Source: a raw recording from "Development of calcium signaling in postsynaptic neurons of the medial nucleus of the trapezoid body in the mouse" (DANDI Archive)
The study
The medial nucleus of the trapezoid body (MNTB) is an auditory brainstem relay of glycinergic neurons, each driven by a giant glutamatergic synapse, the calyx of Held. The authors image calcium in slices from mice aged one day to three weeks, spanning hearing onset at about day 12, during receptor agonists or trains of electrical stimuli.

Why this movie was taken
It is one of many recordings made to compare calcium signalling through different transmitter receptors across ages. Here NMDA, an agonist of NMDA-type glutamate receptors, is applied to a slice from a male mouse at postnatal day 8. Widefield GCaMP fluorescence brightens as calcium rises. Left: fluorescence at one fixed contrast, not bleaching-corrected. Right: dF/F against the first 40 s, smoothed and roughly bleaching-corrected; dark grey is no change. Its range is extremely wide (white +33606%), so changes of tens of percent would hardly show; use the left panel too. The 199 frames run 0 to 600 s, about 3 s apart, binned 3x3. Drug time and dose and spatial scale are not recorded. Motion was not corrected, and widefield includes out-of-focus light.

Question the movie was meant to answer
Does calcium in P8 MNTB cells change when NMDA is applied, and if so when, in which cells and for how long?

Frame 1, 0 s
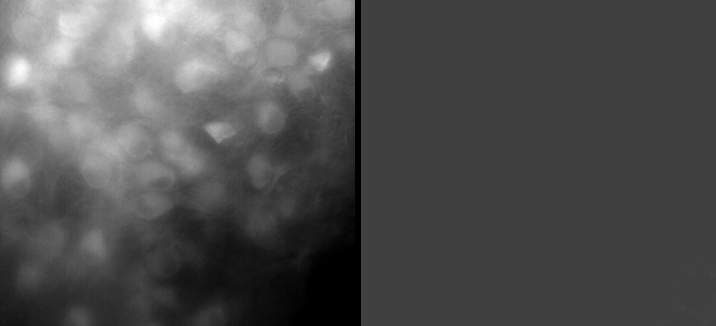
The principal neurons of the MNTB lie packed as round or oval cell bodies, each normally driven by one calyx of Held whose glutamate opens AMPA and NMDA receptors on the soma. At P8, before hearing onset, work in other rodent slices shows large, slow NMDA currents that shrink with maturation. These receptors pass calcium, but magnesium blocks them near resting potential, so bath NMDA must act on partly unblocked channels; the depolarisation it produces can then relieve more block and recruit voltage-gated calcium channels and spikes. Pumps, exchangers, the endoplasmic reticulum and mitochondria remove the calcium. GCaMP reports the balance of entry and removal.

The slice appears to be at rest: most somata glow modestly, and several show a dimmer, off-centre round area with a thin rim, probably a nucleus that largely excludes GCaMP. A few cells are much brighter, including compact, angular ones that may be calcium-loaded or injured by slicing, though strong GCaMP expression would look the same. Brightness therefore cannot rank their calcium. The hazy glow around the somata mixes neuropil with out-of-focus cells. The uniform dF/F panel belongs to the baseline itself, so it shows no departure yet but cannot prove silence.

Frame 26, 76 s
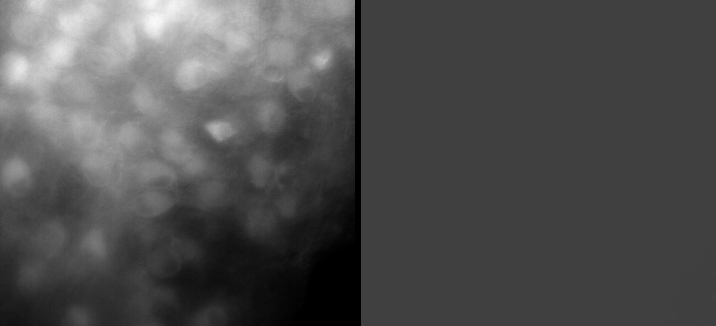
The MNTB neurons are mostly quiet to 76 s, with no lasting, tissue-wide calcium rise, but a few cells change on their own. The very bright soma at the tissue's far edge brightens by about 6% in a single frame at 18 s and falls back within 3 s; a small profile in the bright packed tissue does the same, more weakly, at 21 s. Such brief, solitary events fit spontaneous spiking or a burst of transmitter release onto one cell, with calcium quickly cleared. One soma near the tissue border climbs by nearly a tenth between about 12 and 40 s, while one in the packed group loses about as much by 27 s, so single-cell levels wander, although slow refocusing could contribute. NMDA may not yet have reached the tissue, or magnesium may still block most of its receptors; the frames cannot separate these.

The slice jolts for one frame at 27 s, which mimics activity at cell edges. Otherwise focus drifts slowly: some nuclear outlines fade and a small ring-shaped profile near the bright angular cells sharpens. The whole field fades by about 2% per minute, probably bleaching. The compact, angular cells stay bright throughout, as injured, calcium-loaded neurons do in slices of this age (PMC11232372), though strong expression remains possible.

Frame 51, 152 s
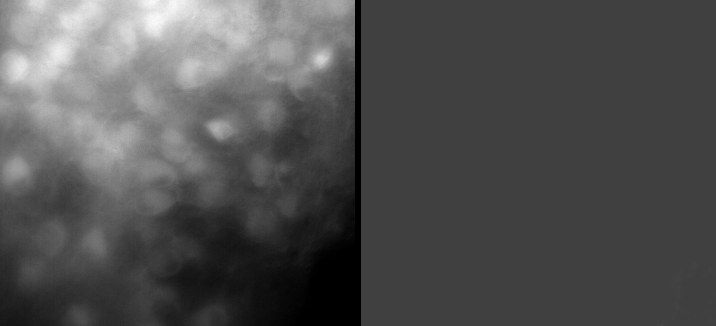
A few scattered cells take on calcium before the rest of the MNTB, so the response begins cell by cell. One blurred soma in the packed group steps up by about 4% at 115 s and keeps climbing, while its neighbours stay flat. At 145-148 s the compact bright cell near the tissue's edge starts to rise, and by 152 s it is about 17% above its earlier level. A small, dim cell at the dark tissue border brightens by half from 148 to 152 s together with a long, thin process, which marks it as a neuron or glial cell with calcium rising along its length. The isolated soma on the packed group's outer flank joins by 152 s, when the whole field has lifted by a few percent.

This spread of leaders fits NMDA arriving first at exposed edges, or reaching cells whose receptors are less magnesium-blocked or whose resting voltage is less negative. The earlier soma could instead be firing spontaneously, since it begins more than 30 s before the others. The angular bright cell has barely moved. Focus keeps drifting slowly, but that does not explain abrupt rises in separate cells and along a process.

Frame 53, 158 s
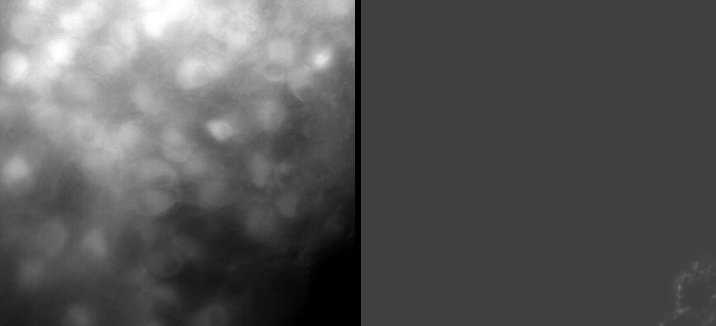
The MNTB neurons now enter a shared calcium rise, the first strong tissue-wide response. Between 152 and 158 s the densely packed somata, the sparser somata and the neuropil haze around them all brighten step by step. The cells that led stay ahead: the compact edge cell is more than a fifth above its resting level and the small cell at the dark border far more, while many packed somata have gained about a tenth or less. A lamp change would scale every cell alike, so this unevenness points to calcium entry. NMDA reaching the slice would explain the timing: open NMDA receptors depolarise the neurons, relieving magnesium block and perhaps recruiting calcium channels and spikes.

Out-of-focus cells probably supply much of the haze, and they also lift the area of the angular cell nearer the centre, which brightens by nearly a tenth without standing out further from its surroundings. The speckled ring in the dF/F panel lies beyond the tissue edge, where a near-zero baseline inflates slight stray light; it is not a responding cell. Its faint trace at 152 s fits a general rise that had just begun.

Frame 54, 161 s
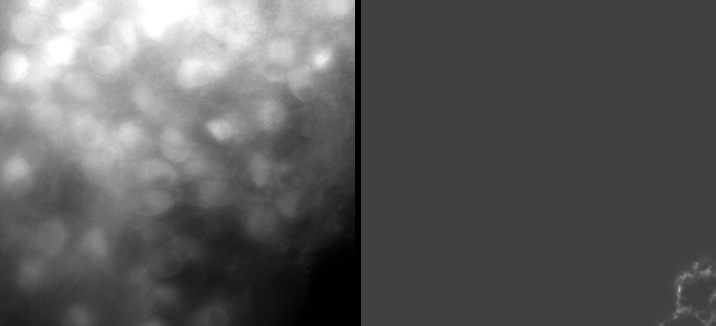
The shared calcium rise is now gathering strength within the MNTB cell bodies, with entry still outrunning removal. In about 3 s most somata brighten by a further 5-10%, and several round ones stand out more sharply from the haze. This points to calcium accumulating in the principal neurons themselves, not only in the neuropil or out-of-focus cells. The large bright soma pair and a round soma in the middle of the packed group make the clearest absolute gains; the elongated soma between them, and the dimmer somata outside the group, rise by a similar fraction from lower levels. The angular cell brightens by about 6% too, but so does the tissue around it, so its own share cannot be told.

NMDA is probably opening receptors across the tissue, with depolarisation relieving more magnesium block and perhaps recruiting calcium channels. Differences between cells may reflect drug access, receptor number or GCaMP level. The brightest cells are reaching the top of the recording's intensity range, so their further gain will be hidden. No cell has visibly begun to recover.

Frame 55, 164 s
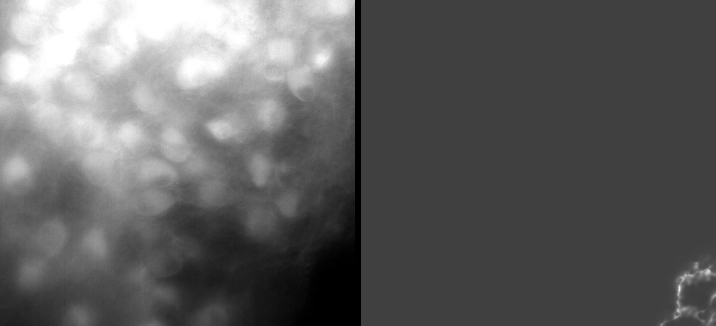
The calcium rise is still climbing and involves MNTB neurons across the field, so entry continues to exceed removal. The elongated soma that was less conspicuous at 161 s now stands out from its surroundings, so it is a slower riser rather than unresponsive. Somata on the flank nearer the compact edge cell brighten, and those in the sparser, dimmer tissue at the opposite end gain a similar fraction, about 7-9% in these 3 s. Their smaller absolute change reflects their lower starting brightness, from less GCaMP, depth or uneven illumination, and does not by itself mean fewer NMDA receptors.

One soma brightens as a crescent around a persistently dark, off-centre area, which fits indicator in the cytoplasm reporting calcium while a nucleus largely excludes it. The haze rises too, probably from responding dendrites and deeper somata. Sustained receptor opening, reinforced by depolarisation, would explain this steady build-up better than brief spontaneous firing. The brightest tissue has reached the recording's upper limit, so a plateau there would be hidden.

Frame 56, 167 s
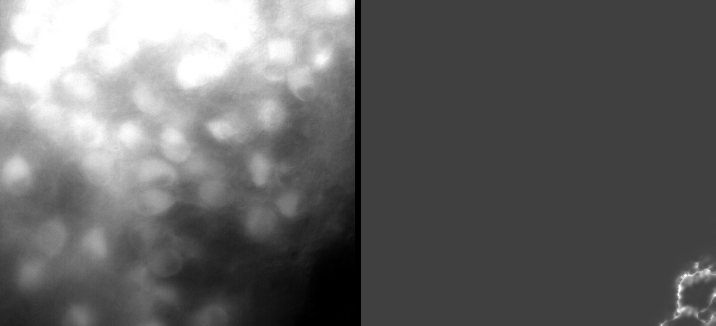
Calcium keeps accumulating in the MNTB cell bodies, with no sign yet that pumps, exchangers or organelles have caught up with entry. The packed somata brighten again within 3 s, while the darker gaps between them change less. The elongated soma and its round neighbours therefore stand out more clearly. This strengthens the case for a rise inside the neurons rather than only in deeper, blurred tissue. One soma in the group now shows a bright surround with a dimmer centre, again fitting cytoplasmic GCaMP around a nucleus.

Somata in the sparser tissue take part as well: the triangular one gains about a tenth in this step, much like the packed cells. The angular cell gains only about 3%, so its slow brightening is already flattening and may be mostly light from its neighbours. Steady growth across many cells fits NMDA receptors held open by the agonist, probably with voltage-gated calcium channels recruited by depolarisation; release from internal stores could add to it. More of the brightest region is reaching the recording's upper limit, which hides whether those cells are still rising.

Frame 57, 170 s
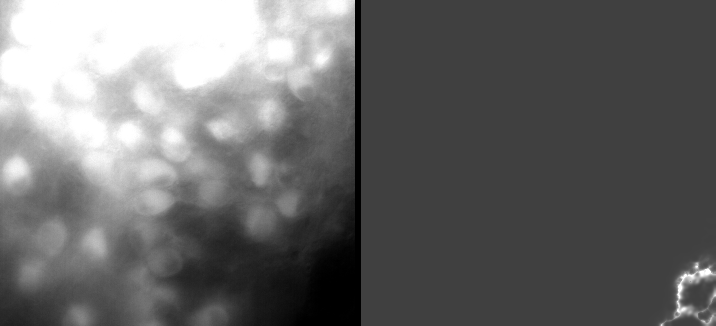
The MNTB neurons are still loading calcium, in the sparser tissue as well as in the packed group. The elongated soma and its round neighbour brighten clearly within 3 s, as does the isolated soma on the group's outer flank, which gains about 11%. The two oval somata at the group's lower border gain 10-15% and keep their dark, off-centre, probably nuclear areas, and the round and triangular somata in dimmer tissue rise by about a tenth. Entry through NMDA receptors, probably aided by voltage-gated channels, therefore still outpaces removal in most cells. The dark tissue between them rises by a comparable fraction but a much smaller amount, probably light spread from responding cells and neuropil.

The soma with a dimmer centre at 167 s now looks almost evenly bright, but clipping at the recording's upper limit and out-of-focus cytoplasm could hide its nucleus, so this does not show calcium entering it. The angular cell and the compact edge cell still climb, but by only 1-3%. The compact cell, first to rise, is thus nearing its plateau while later cells accelerate.

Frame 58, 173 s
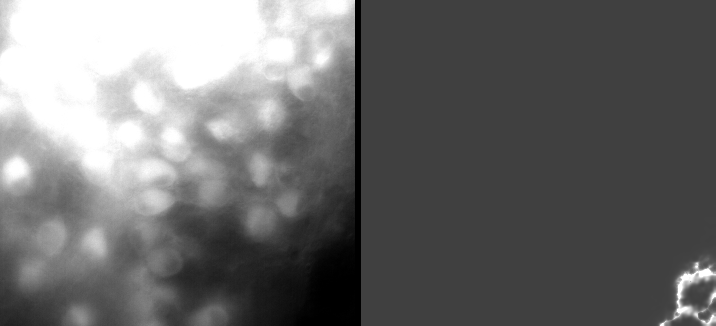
The calcium rise is still building, but its pace now differs from cell to cell. A soma at the border of the brightest tissue, already climbing for several frames, now stands out sharply as it reaches the recording's upper limit. The isolated flank soma, the two oval somata and the round and triangular somata in dimmer tissue each gain another 8-9%, while the elongated soma, the compact edge cell and the angular cell add only 1-3% and are nearing a plateau. Measured against their surroundings, somata near the compact edge cell are already well past half of their rise, while the round soma in the dimmer tissue is only now reaching that point, so the response is staggered by several seconds.

Such a stagger fits neurons crossing a threshold at different times: NMDA current depolarises each cell until magnesium block eases and, probably, calcium channels or spikes add to entry. Uneven drug access or depth in the slice could produce the same order. The oval somata keep persistently dark, probably nuclear areas. No cell shows convincing recovery, although clipping now hides more of the strongest responders.

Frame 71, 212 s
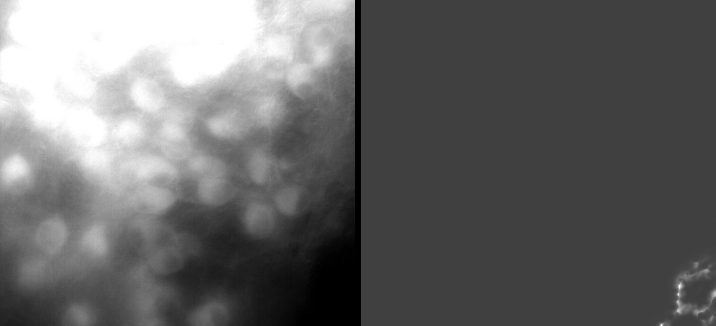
The MNTB neurons pass their calcium peak and begin a slow, partial recovery, so removal now exceeds entry in many of them. Somata that stay within the recording's range peak at about 176-182 s, and the elongated soma, the oval somata and the sparser somata are dimming by about 188 s. By 212 s roughly a quarter of the rise has been lost where it can be measured; the most saturated cells cannot be judged. The fall is slower than the rise, most of which took under 20 s. This fits pumps, exchangers and mitochondria working against lingering entry. NMDA washout, receptor desensitisation or calcium-dependent inactivation could each have reduced that entry.

The tissue itself moves and refocuses faster just after the peak: its sideways drift speeds up about fivefold near 190-205 s, the compact edge cell blurs, and border somata become rounder and clearer. Swelling from ion and water entry into strongly activated neurons could push the slice, and similar acceleration accompanies the response in other agonist recordings of this study. A change in bath flow or pressure at the drug switch could do the same, so swelling is not shown. The refocusing makes single-cell dimming less certain.

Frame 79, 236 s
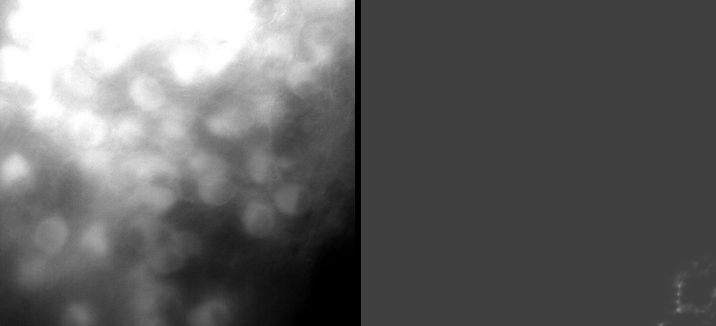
The MNTB neurons continue their slow recovery, with calcium removal still ahead of entry in the strong responders. Between 212 and 236 s, the saturated zone retreats and a round soma at its margin emerges with a visible outline. The elongated soma and its neighbours fade gradually along with the haze, with no cell dropping abruptly or showing a second rise. Such a smooth, shared decline suggests that NMDA drive is weakening across the tissue while pumps, exchangers and probably mitochondria clear a large load. Lingering agonist or calcium returning from mitochondria could prolong it.

The isolated flank soma remains bright but loses about a fifth of its remaining rise, as do the round and triangular somata in dimmer tissue; the elongated soma loses about a third, so recovery, like onset, differs between cells. The signal in unclipped tissue falls at about 15% per minute, far faster than the 2% per minute fade before the response, so bleaching alone is a poor explanation. Several somata near the dark tissue edge gain crisper rims while others blur; continuing movement through focus explains this without a calcium change. The brightest cells remain saturated, so their recovery cannot be timed.

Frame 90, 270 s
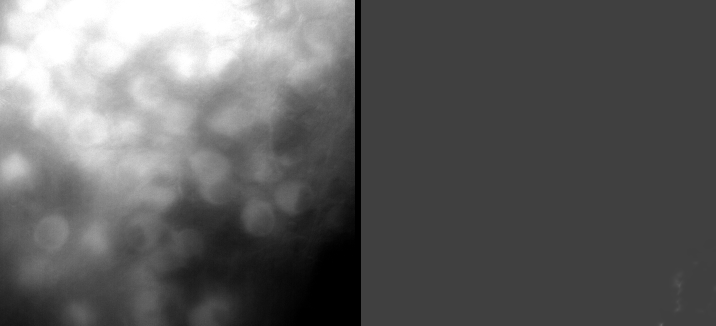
Even the most strongly loaded MNTB neurons are now clearing calcium, so recovery extends to cells whose saturation previously hid it. From about 255 s, round somata separate from the retreating saturated zone, one of them with a complete outline, while the haze between the packed cells thins. By 270 s about half of the rise has gone where it can be measured. The decline is smooth and shared, with no second rise, which fits weakening NMDA drive and steady extrusion and buffering. It runs at about 10% per minute, several times the slow fade seen before the response, so bleaching alone is unlikely to explain it.

Recovery is still incomplete: part of the tissue remains saturated, as it was not before the response. Lingering agonist or calcium leaking back from mitochondria could sustain this. The isolated flank soma now dims and blurs slightly.

Focus drift limits single-cell timing. The round soma in the middle of the group fades as its edge softens, while an oval soma at the lower border gains a crisper outline without clearly brightening.

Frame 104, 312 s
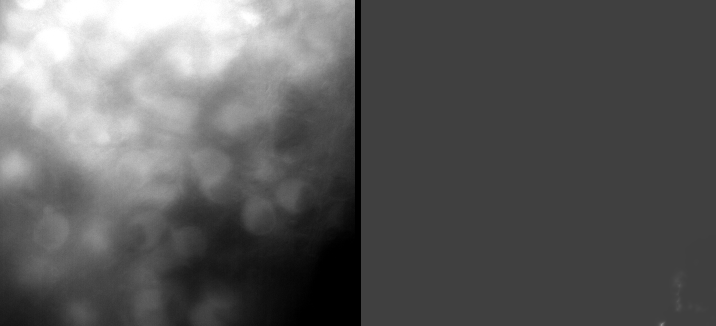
The MNTB neurons keep clearing calcium, more slowly and without reaching rest, so removal only modestly exceeds entry. From 270 to 312 s the packed somata and the haze between them fade together, with no second rise. One round soma in the brightest group stays saturated while its neighbours dim, so it stands out more clearly. It may hold a larger load, clear it more slowly or simply express more GCaMP. The isolated flank soma continues to dim and blur.

The round soma at the group's margin loses its outline while a small bright spot appears beside it, and the round soma in the sparser tissue now shows a small bump on its rim. These could be membrane blebs from calcium or osmotic stress; in cultured neurons NMDA makes dendrites bleb after about four minutes (PMC11816953). Processes drifting into focus are at least as likely. The decline, about 8% per minute, remains well above the fade before the response, so bleaching probably contributes only a minor part of it.

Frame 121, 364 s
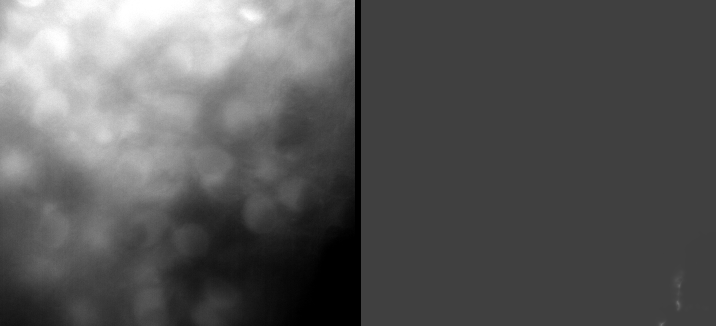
The MNTB neurons continue a slow, shared recovery, with calcium removal only slightly ahead of entry more than three minutes after the rise began. From 312 to 364 s the packed somata and the haze between them dim smoothly, with no second rise, and the saturated zone shrinks. The round soma that had stayed saturated in the brightest group now begins to dim, so its load, too, is probably clearing. This long tail would fit residual NMDA drive or mitochondria slowly returning stored calcium. The fade, now about 6% per minute, is still about three times that seen before the response, so bleaching probably accounts for only part of it.

The small bright spot and the bump on the round soma in sparser tissue persist without growing, which gives no support to progressive blebbing. That soma's rim fades while a neighbour's outline sharpens, as expected from focus drift. The compact edge cell stands out less than before the response and shows no new rise; its signal falls with that of its surroundings.

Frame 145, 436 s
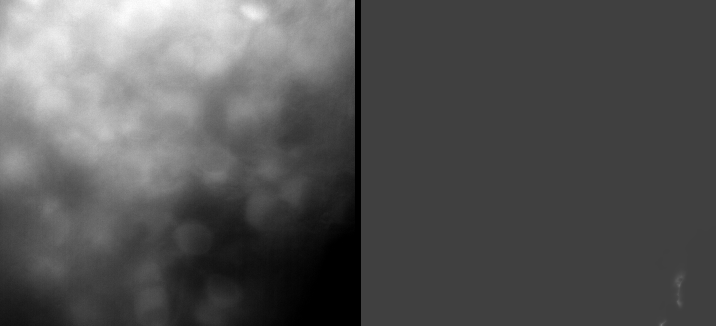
The MNTB neurons keep easing down from their calcium load with no second rise, so removal still appears slightly ahead of entry more than four minutes after the response began. Between 364 and 436 s the packed somata and the haze around them dim together, smoothly and without any cell breaking step, and the last of the saturated zone disappears. The round soma in the brightest group that had cleared late now fades into its neighbours, so its earlier prominence no longer marks it as distinct. The uniform fade, about 4-5% per minute, is twice the rate seen before the response. Weak residual NMDA drive or slow mitochondrial calcium return could shape it, with bleaching contributing up to about half, so this tail is an unreliable measure of clearance.

The small bright spot dims and softens rather than growing, further weakening the blebbing idea. A round soma near the dark tissue gains a crisp rim while the oval soma above it keeps only a bright lower edge and other somata blur, as continued focus drift would produce.

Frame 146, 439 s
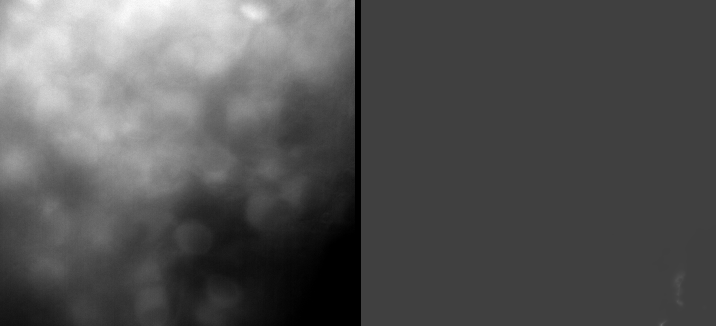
The MNTB neurons show no new calcium event in these 3 s. The field drops by about 1.3% in a single step, in bright somata, dim somata and the dark gaps alike, and no cell rises or falls on its own. A change so abrupt and so widely shared is better explained by the lamp or camera than by calcium, and a similar one-frame dip at 415 s reversed at once. The slow balance between calcium entry and removal is therefore probably unchanged, with removal still slightly ahead.

The fine texture points to focus: faint curved edges become clearer beneath one bright soma and within the packed group, while the rim of the oval soma near the dark tissue changes in clarity. The cells keep their positions, so a small axial shift is more likely than swelling or movement of the neurons. The stray-light signal beyond the tissue also weakens, as expected if less light was collected overall.

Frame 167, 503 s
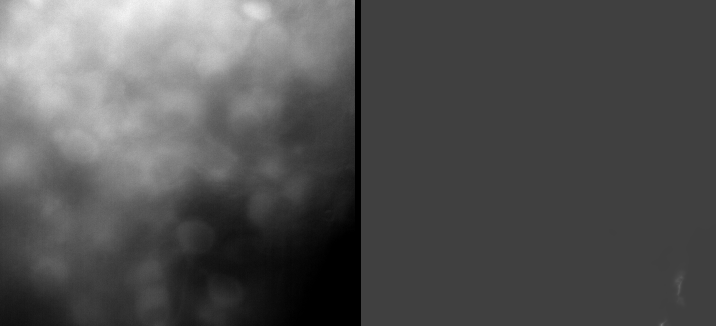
The MNTB neurons continue their slow, shared decline with no second rise, so any remaining NMDA drive is too weak to reload them. Between 439 and 503 s the packed somata and the haze around them dim slightly and smoothly, and no cell rises or drops on its own. More than five minutes after onset, calcium is probably settling toward balance, with removal slightly ahead of entry. The fade is now 3-4% per minute, approaching the 2% per minute seen before the response. Bleaching could therefore supply much of it, and a persistently raised calcium level cannot be told from a completed recovery here.

One oval soma at the margin of the packed group gains a thin curved rim from about 473-482 s, clearest by 491-503 s. Its interior does not brighten with the rim, so its membrane or cytoplasmic edge is probably coming into focus rather than the cell taking on calcium. A soma beside the dark tissue loses its outline meanwhile, and the cells shift slightly together, which fits slice drift better than swelling.

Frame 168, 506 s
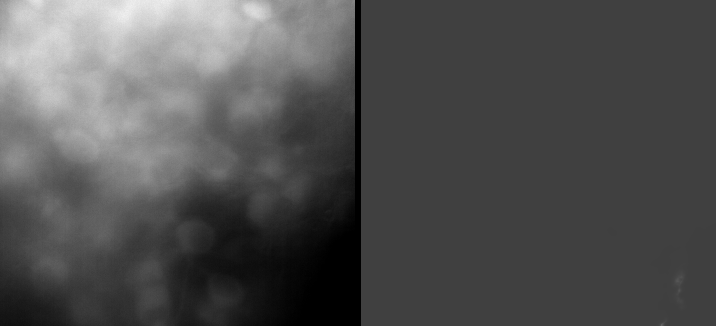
The MNTB neurons show no new calcium event in these 3 s. The packed somata, the dimmer tissue and the haze between them drop together by about 1.6% in one step, and no cell rises or falls on its own. The same kind of sudden shared dip occurred at 439 s and was partly undone in the next frame, so the lamp or camera is the likely source rather than faster calcium clearance. Entry through any remaining NMDA receptors is probably still matched or slightly exceeded by removal.

The oval soma at the group's margin supports a focus reading of its outline: its thin, curved rim softens while its interior stays at nearly the same level, and a soma nearer the dark tissue looks slightly better outlined. A calcium change should alter the cytoplasmic signal as well as the edge. The neurons keep their size and arrangement, so there is no sign of swelling or of a second response.

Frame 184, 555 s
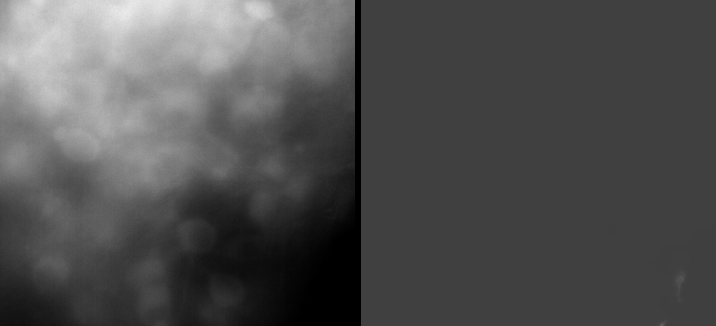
The MNTB neurons still show no second calcium response, so any NMDA drive left nearly seven minutes after onset is too weak to reload them visibly. From 506 to 555 s the packed somata and surrounding haze dim only slightly and together. Calcium entry and removal are probably close to balance. The fade, about 3% per minute, is only a little faster than before the response, so bleaching could account for most of it, and neither complete recovery nor a persistent plateau is established.

One oval soma beside a darker gap in the packed group becomes better defined from about 521 s, and a small rounded lobe at its end stands out more clearly. The lobe is already faintly present at 506 s and does not clearly enlarge, so it is probably a neighbouring process or small cell coming into focus; a membrane bleb is possible but unsupported. Somata nearer the dark tissue lose their outlines over the same period, as expected if axial drift brings different depths into focus rather than calcium changing in opposite directions.

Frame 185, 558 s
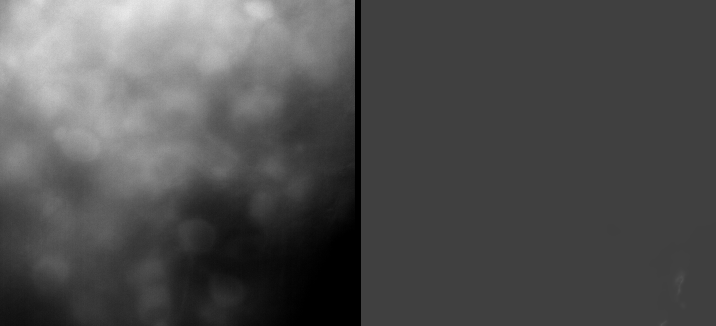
The MNTB neurons show no new calcium event in these 3 s. Bright and dim tissue drop together by about 1.5% in one step, and no cell rises or falls on its own. Sudden shared dips at 439 and 506 s looked the same and were partly undone in the next frame, so the lamp or camera is the likely cause. Calcium entry and removal are therefore probably still near balance.

The oval soma beside the darker gap keeps its shape, and its small rounded lobe stays the same size and in the same place. The outlines of both differ only slightly in clarity, without a separate change in their interior signal. This gives no support to a growing bleb and is consistent with a neighbouring process or small cell near the focal plane. The neurons show no visible swelling, rearrangement or second response to NMDA.

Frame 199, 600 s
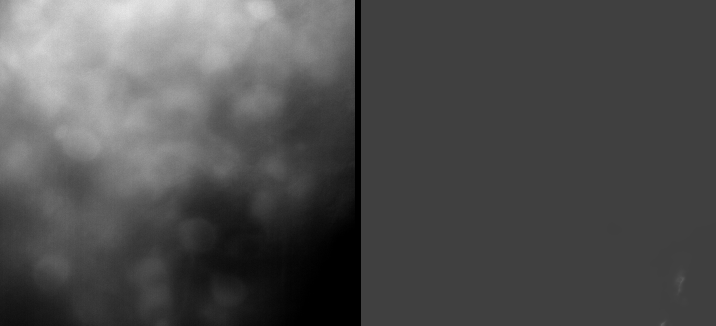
The MNTB neurons finish the recording without a second calcium response, more than seven minutes after the rise began. From 558 to 600 s the packed somata and the haze between them fade very slightly together, at about the same rate as before the response, so entry and removal are probably near balance and bleaching could explain the fade. The oval soma's outline softens a little, while its rounded lobe neither grows nor detaches, which still favours a neighbouring process or small cell near focus over a bleb.

Across the movie, a few cells rose first, the clearest at 145-152 s, and most neurons in packed and sparser tissue followed from about 152-155 s, peaked near 176-182 s and declined over minutes. NMDA receptor opening, probably reinforced by depolarisation and calcium channels, is the likely cause, but the unknown drug time leaves that link inferred. The field ends close to its brightness before the response. Since bleaching should have left it dimmer, some calcium may still be raised, but clipping, bleaching and focus drift prevent saying whether any cell fully returned to rest.

